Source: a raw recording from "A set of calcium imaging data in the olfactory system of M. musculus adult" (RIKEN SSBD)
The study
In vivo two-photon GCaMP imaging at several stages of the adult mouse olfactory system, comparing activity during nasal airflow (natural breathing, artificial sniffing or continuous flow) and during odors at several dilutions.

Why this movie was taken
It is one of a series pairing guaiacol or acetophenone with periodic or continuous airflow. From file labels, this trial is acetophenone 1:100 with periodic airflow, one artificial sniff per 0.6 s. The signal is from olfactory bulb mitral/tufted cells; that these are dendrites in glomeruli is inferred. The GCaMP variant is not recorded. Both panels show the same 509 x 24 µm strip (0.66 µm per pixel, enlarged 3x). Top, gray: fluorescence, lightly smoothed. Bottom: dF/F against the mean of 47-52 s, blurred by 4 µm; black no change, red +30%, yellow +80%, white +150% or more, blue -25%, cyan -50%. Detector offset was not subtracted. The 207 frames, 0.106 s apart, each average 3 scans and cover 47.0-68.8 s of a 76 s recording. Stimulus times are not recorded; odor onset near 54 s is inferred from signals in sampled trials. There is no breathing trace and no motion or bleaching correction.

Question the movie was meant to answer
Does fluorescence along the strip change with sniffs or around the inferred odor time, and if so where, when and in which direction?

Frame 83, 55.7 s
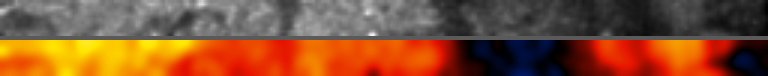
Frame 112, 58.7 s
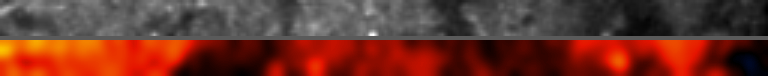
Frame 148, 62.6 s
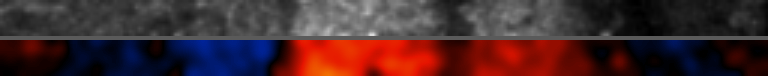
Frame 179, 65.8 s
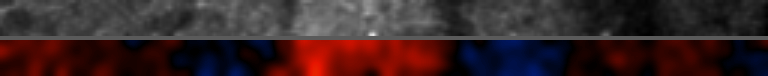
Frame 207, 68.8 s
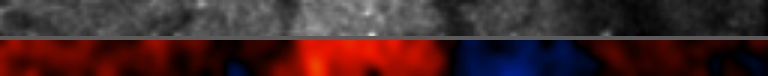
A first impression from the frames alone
Airflow response several times larger after odor, emerging from a silent period rather than decaying from the odor response. Frames and notes: the central tufts crest at 11-18% before odor, barely cycle at 61.2-61.9 s, then grow sniff by sniff to about +65% by 65 s and still reach +64% at 68.6 s. The territory keeps sharp edges, and the opposite neighbour shows no gain. Inference: a simple odor tail should be largest just after offset and shrink, and should still suppress the former leader. Instead the response passes through silence, grows, and the leader cycles almost normally. Odor-specific sensitisation to airflow, or disinhibition within one glomerulus, fits better. A very low residual concentration acting on high-affinity receptors recovering from desensitisation is still possible. The gain repeats in a second acetophenone trial and a guaiacol trial and is absent as a rhythm under continuous flow (earlier notes).

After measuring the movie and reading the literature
One glomerulus answers sniffs twice as strongly after odor
In three of three recordings with sniff-like airflow, one small input unit of a mouse's smell center went quiet just after an odor and then answered each sniff about twice as strongly as before for at least five seconds, though leftover odor could be the cause.

First, the limits. The tests that would identify the cause (an odor sensor at the nostril, a blank trial, an odor that does not excite this glomerulus, sensory axon imaging, the last 7 s) cannot be run here. What follows rests on one glomerulus, apparently one animal, three periodic trials.

Mitral and tufted cell dendrites here follow every artificial sniff even without odor. In trial 115 the central glomerulus swings about 25% each way before odor. After about ten sniffs of acetophenone it falls to -40%, and within four sniffs it cycles between about 0 and +105% until the movie ends. In 24 of 24 later cycles across three trials the swing exceeds the largest pre-odor cycle; the mean ratio is 2.2, 2.2 and 2.4. Motion and saturation do not explain it, and the former leader on the same strip does not gain. Frame averaging affects both periods alike.

Two parts of the first reading need correction. The quiet phase is not unique: the former leader also falls below its usual troughs and other excited territories lose most of their swing, so a lifting depression could make any constant later drive look as if it grows from silence. And the gain is not confined to one glomerulus: left and far-right territories gain about 1.6-fold after acetophenone in 16 of 16 cycles each, while after guaiacol the left does not (0 of 8).

Timing cuts both ways. The central rhythm leads its pre-odor rhythm by 36-39 ms in 3 of 3 trials, toward odor timing, as an added odor-like drive predicts; but a stronger airflow drive might act sooner, the far right gains with no lead, and after guaiacol the left and leader lead by 12-18 ms with no gain. Left territory gain depends on the odor despite similar odor responses, favoring chemical identity. Against lingering odor, the plateau is flat for about 4 s, equal for two chemicals, and continuous flow leaves only -2 to +14% tonic change, though adaptation may hide it.

I put weak lingering odor at about 45%, true airflow gain at 35%, altered air after the valve at 12%, disinhibition at 6% and artefact at 2%. 

The nearest paper opened describes post-odor activity in mouse glomeruli as an inverted image of the odor response; another attributes small post-odor transients to incomplete clearance. What is left as new is a sustained, sniff-locked, same-sign excess after a silent gap. The likely source paper and the 2013 afterimage paper could not be read and may show it.

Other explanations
1. True gain of the airflow response in some glomeruli, about 35%. For: flat, equal plateau for two odors; needs sniff pulses; small tonic rise under continuous flow; far right gains after acetophenone (16 of 16 cycles) with no phase shift. The central lead may just be stronger input acting sooner: in single cycles the lead grows from 4-10 degrees at 30-34% amplitude to about 20-25 at 55%, though the first cycle is distorted by the falling signal. Against: gain does not scale with odor response (far right responds most, gains less); odor-dependent gain in the left territory.

2. Changed air after valve switching (trace contaminant or flow), about 12%. For: same plateau for two odors. Against: leader and opposite neighbor gain in 0 of 3 trials on average swing, so a general flow rise is unlikely; a contaminant is not excluded.

3. Disinhibition by silenced neighbors, about 6%. Against: left and leader are back to or above, or only modestly below (0.82-0.94), normal swing while central gain persists. The opposite neighbor's swing stays reduced (0.68-0.79) and it was not excluded as a source; inhibition from outside the strip is untested.

4. Motion, focus, saturation or processing, about 2%. Against: checks.

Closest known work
Nearest opened: PMC13066794 (passages and methods). Mouse mitral/tufted dendrites in glomeruli and locust projection neurons; ON and OFF odor responses anticorrelated, OFF activity lasting seconds. Same: glomerular dendrites, lasting post-odor change, opposite sign in excited and suppressed territories just after offset. What is left as new: a glomerulus strongly excited by odor later becomes more responsive, not less, and the excess is locked to artificial sniffs.

PMC6597857 (opened, passages): artificial inhalation with clean-air trials; small transients right after odor likely reflect incomplete clearance. This is the leading rival here; passages read do not show silence then sustained gain.

PMC8059884 (opened, passages): glutamate onto mitral/tufted cells, including slow return after offset; no regrowth in passages read.

PMC4585128 (abstract and a few passages): weaker glomerular responses after 30 s of odor; opposite sign, odor test.

PMC9352350 (opened, passages): an acetophenone-preferring glomerulus listed at 1E-11; makes trace odor plausible.

PMC13116878 (opened, passages): airflow-driven basal activity differs by glomerulus; no such gain in passages read.

PMC3761593 (Patterson et al. 2013, odor afterimage): not in the open collection, known by title only; it may contain sustained post-odor activity in excited cells.

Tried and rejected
Drift, sniff-locked motion and saturation: rejected. Change of sniff rate: 1.667-1.670 Hz throughout. Build-up over trials: pre-odor swing 48, 47, 41% in 115, 116, 119. Gain proportional to odor response: rejected. Pure scaling of the pre-odor waveform without a timing change: rejected for central, fits far right. My earlier statement that all odor-excited territories undershoot was too wide: only central and leader fall clearly below their pre-odor troughs in 3 of 3 periodic trials; left does so by 1-5 points, far right by 1-3 in two trials and not at all in 119 (-10% against -21%). What is shared is the early loss of swing. The template fit (post = 1.55-1.86 x pre + 0.23-0.28 x odor) is only descriptive, as a larger, earlier airflow response would fit similarly.

Processing: each frame averages three scans and there are 5.6 frames per sniff, which clips crests but equally before and after; the movie is an excerpt ending at 68.8 s, so the plateau's end is unseen; my measure uses gray fluorescence, not the color panel, so the 47-52 s baseline cannot create the gain; one optical plane.

